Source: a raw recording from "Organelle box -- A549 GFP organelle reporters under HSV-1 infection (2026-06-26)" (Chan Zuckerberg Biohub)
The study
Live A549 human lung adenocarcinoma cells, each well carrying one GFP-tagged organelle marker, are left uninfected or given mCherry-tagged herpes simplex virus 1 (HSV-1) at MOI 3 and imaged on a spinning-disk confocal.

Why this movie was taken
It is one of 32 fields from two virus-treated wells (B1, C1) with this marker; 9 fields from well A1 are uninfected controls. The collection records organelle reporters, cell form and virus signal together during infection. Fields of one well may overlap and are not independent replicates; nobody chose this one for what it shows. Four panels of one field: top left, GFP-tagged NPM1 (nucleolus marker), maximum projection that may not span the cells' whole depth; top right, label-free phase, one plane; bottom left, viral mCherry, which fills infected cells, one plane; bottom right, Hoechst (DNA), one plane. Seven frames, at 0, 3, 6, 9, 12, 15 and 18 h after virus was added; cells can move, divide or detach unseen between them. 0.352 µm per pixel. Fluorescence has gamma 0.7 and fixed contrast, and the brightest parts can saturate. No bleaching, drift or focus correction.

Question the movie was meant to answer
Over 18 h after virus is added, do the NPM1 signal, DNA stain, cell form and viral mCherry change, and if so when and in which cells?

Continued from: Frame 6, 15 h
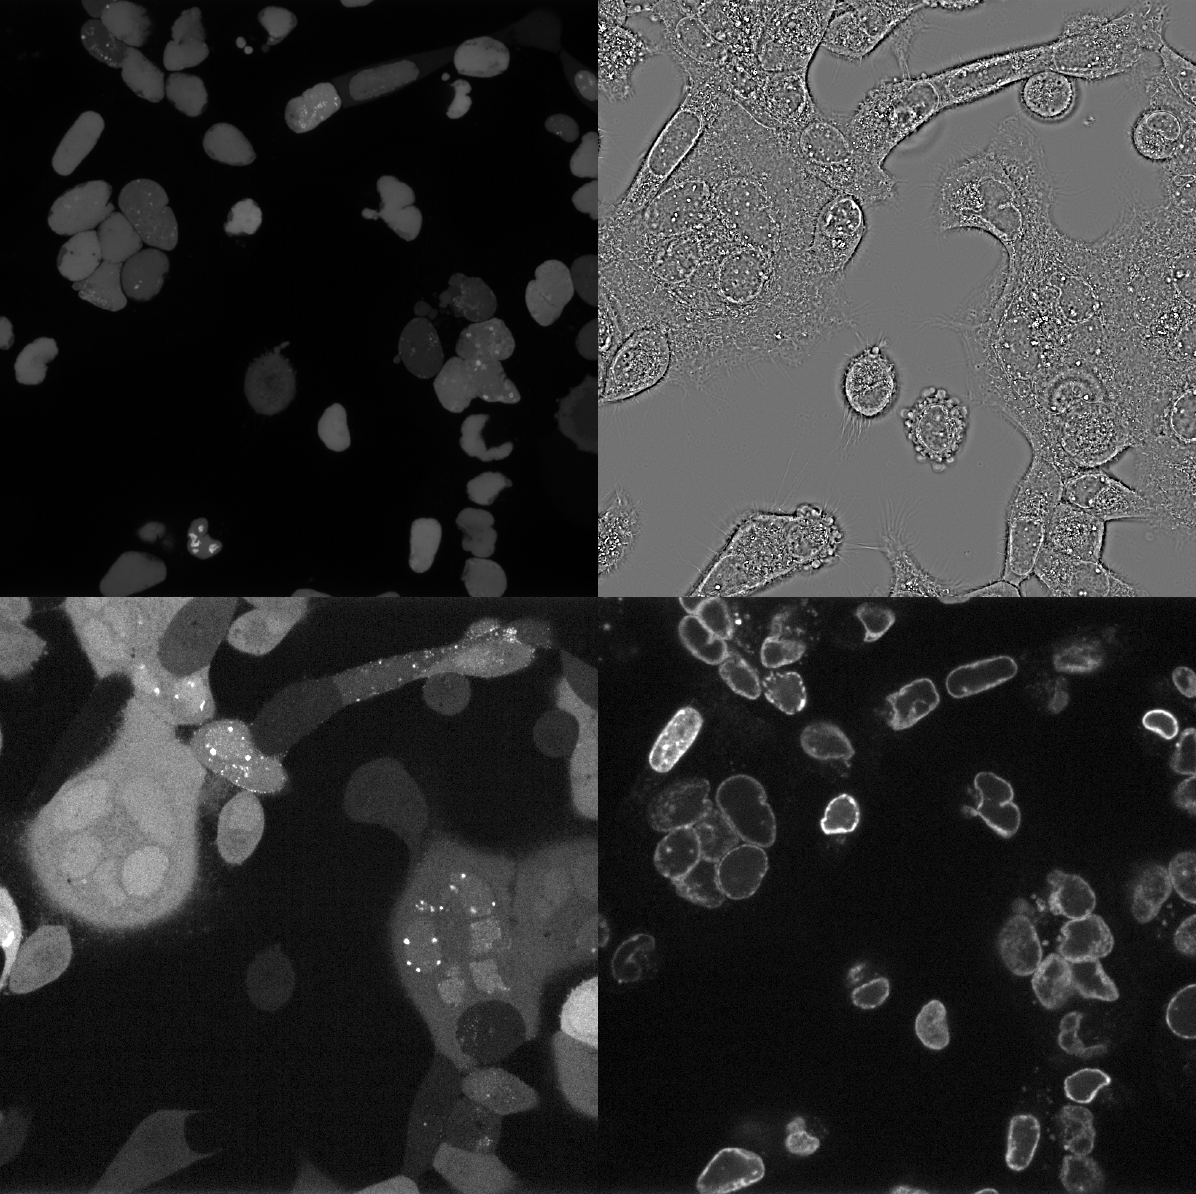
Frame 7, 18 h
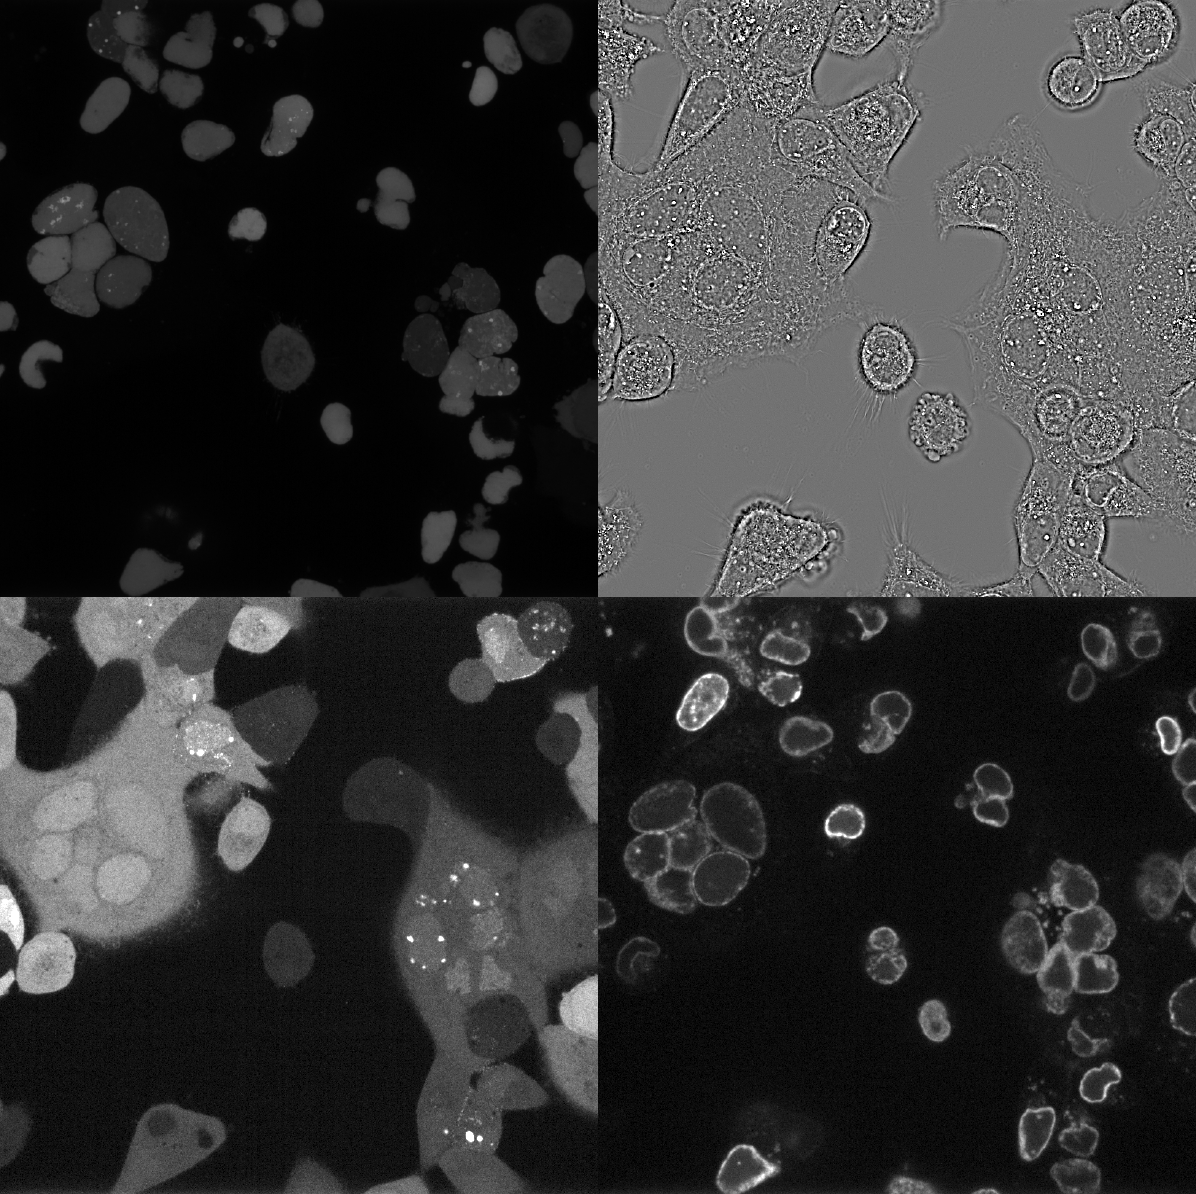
The infection is still building by cell fusion and retraction. At 15 h the small mCherry cell with bright grains had cytoplasm about half as bright as the left-hand body; the two are now equal with no edge between them, and the grains have gathered around its nucleus, as expected if they have joined. The right-hand group's mCherry now runs almost without a step into cells below that were about a third as bright, though phase still shows some borders, so fusion there is less certain.

The long upper cells have retracted into compact or rounded cells. NPM1 fills the whole body of one that contains a small rimmed nucleus and scattered Hoechst, probably another leaking nucleus.

NPM1 dispersal is not a one-way loss: one nucleus in the left-hand body now holds brighter irregular patches, perhaps nucleolar remnants regrouping or a change in projected overlap. Its largest nucleus has swollen to about 450 µm², consistent with growing replication compartments.

The shrunken nucleus with compact nucleoli near the bottom has left only faint NPM1 remnants. The infected cell beside it has brightened, and two round mCherry-free holes inside it lie where the remnants are, so it may have engulfed its dying neighbour; overlap of the two is also possible. The blebbing cell near the centre remains mCherry-negative with smooth NPM1, so its injury still cannot be assigned to infection.

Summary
HSV-1 expresses its genes and replicates its DNA in the host nucleus, where NPM1 concentrates in nucleoli by reversible assembly. At 0 and 3 h, no mCherry was visible and about two-thirds of nuclei had compact NPM1 bodies; others were already smooth. Viral mCherry first appeared at 6 h in a few upper-left cells, and the sheet was opening. By 9 h, one strongly expressing body held about six clustered nuclei, probably through fusion driven by viral glycoproteins; most mCherry-positive nuclei had lost clear nucleoli and had Hoechst rims around dim interiors, as expected if viral replication compartments pushed chromatin outward. At 12 h NPM1 was mostly smooth in expressing cells and a few nuclei were enlarged. By 15 h expression had reached about nine in ten nuclei, later ones perhaps by secondary spread, the left-hand body had probably absorbed the cells above it, and GFP filled the cytoplasm of a rounded cell and of a bright cell at the right edge. At 18 h, infected cells had fused further or retracted, almost no compact nucleoli remained, and scattered NPM1 patches persisted in the fused groups.

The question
Largely answered. Nuclei in mCherry-positive cells rise from none at 3 h to about 20, 41, 74, 91 and 96% at 6 to 18 h. Nuclei with clear NPM1 nucleoli fall from 65% to 46% at 6 h, 17% at 12 h and none at 18 h, and rimmed nuclei rise from 11% to 30% at 6 h and 71% at 18 h. Mean nuclear NPM1 signal roughly halves, against a drop of about 14% in controls, though dispersal itself may lower a projected signal. At 9 h nucleoli are lost mainly in mCherry-positive cells. Cell form changes through probable fusion, rounding and retraction. Two other virus-treated fields, one from each well, lose nucleoli and gain rims in the same order. Two uninfected A1 fields do not: they keep nucleoli in most nuclei, almost never show rims, and close their gaps. This argues against imaging or culture stress as the main cause. Cause is less clear cell by cell: smooth NPM1 exists at 0 h and in controls, some cells marginate or bleb before mCherry appears, and the central blebbing cell never gains it. Three-hour gaps prevent secure tracking.

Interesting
1. GFP fills a rounded, weakly mCherry-positive cell below the centre and a strongly positive cell at the right edge at 15 and 18 h, while Hoechst rims remain. Evenly GFP-filled cells in the controls had condensed mitotic chromosomes. HSV-1 can impair pores and the nuclear envelope (PMC6584977), so leakage is plausible. I am confident GFP redistributed, but not of the cause; a nuclear-envelope marker, a nuclear-import reporter and frequent imaging would separate rupture from altered transport.

2. Nuclei in one probably fused group differ: from 12 h, some right-hand nuclei carry bright mCherry foci near their edges, while others look more even. Nuclei may keep separate infection histories after fusion, or the foci may be reporter aggregates. The difference is clear, its meaning uncertain; capsid and ICP8 staining would test it.

3. A round, mCherry-poor cell with a crescent nucleus sits within or over the right-hand group from 12 h, and at 18 h an infected cell near the bottom has mCherry-free holes around its neighbour's NPM1 remnants. These could be engulfed, vacuolated, overlapping or merely unfused cells. Confidence is low; membrane labelling with z-stacks, then ROCK inhibition, would test for entosis.

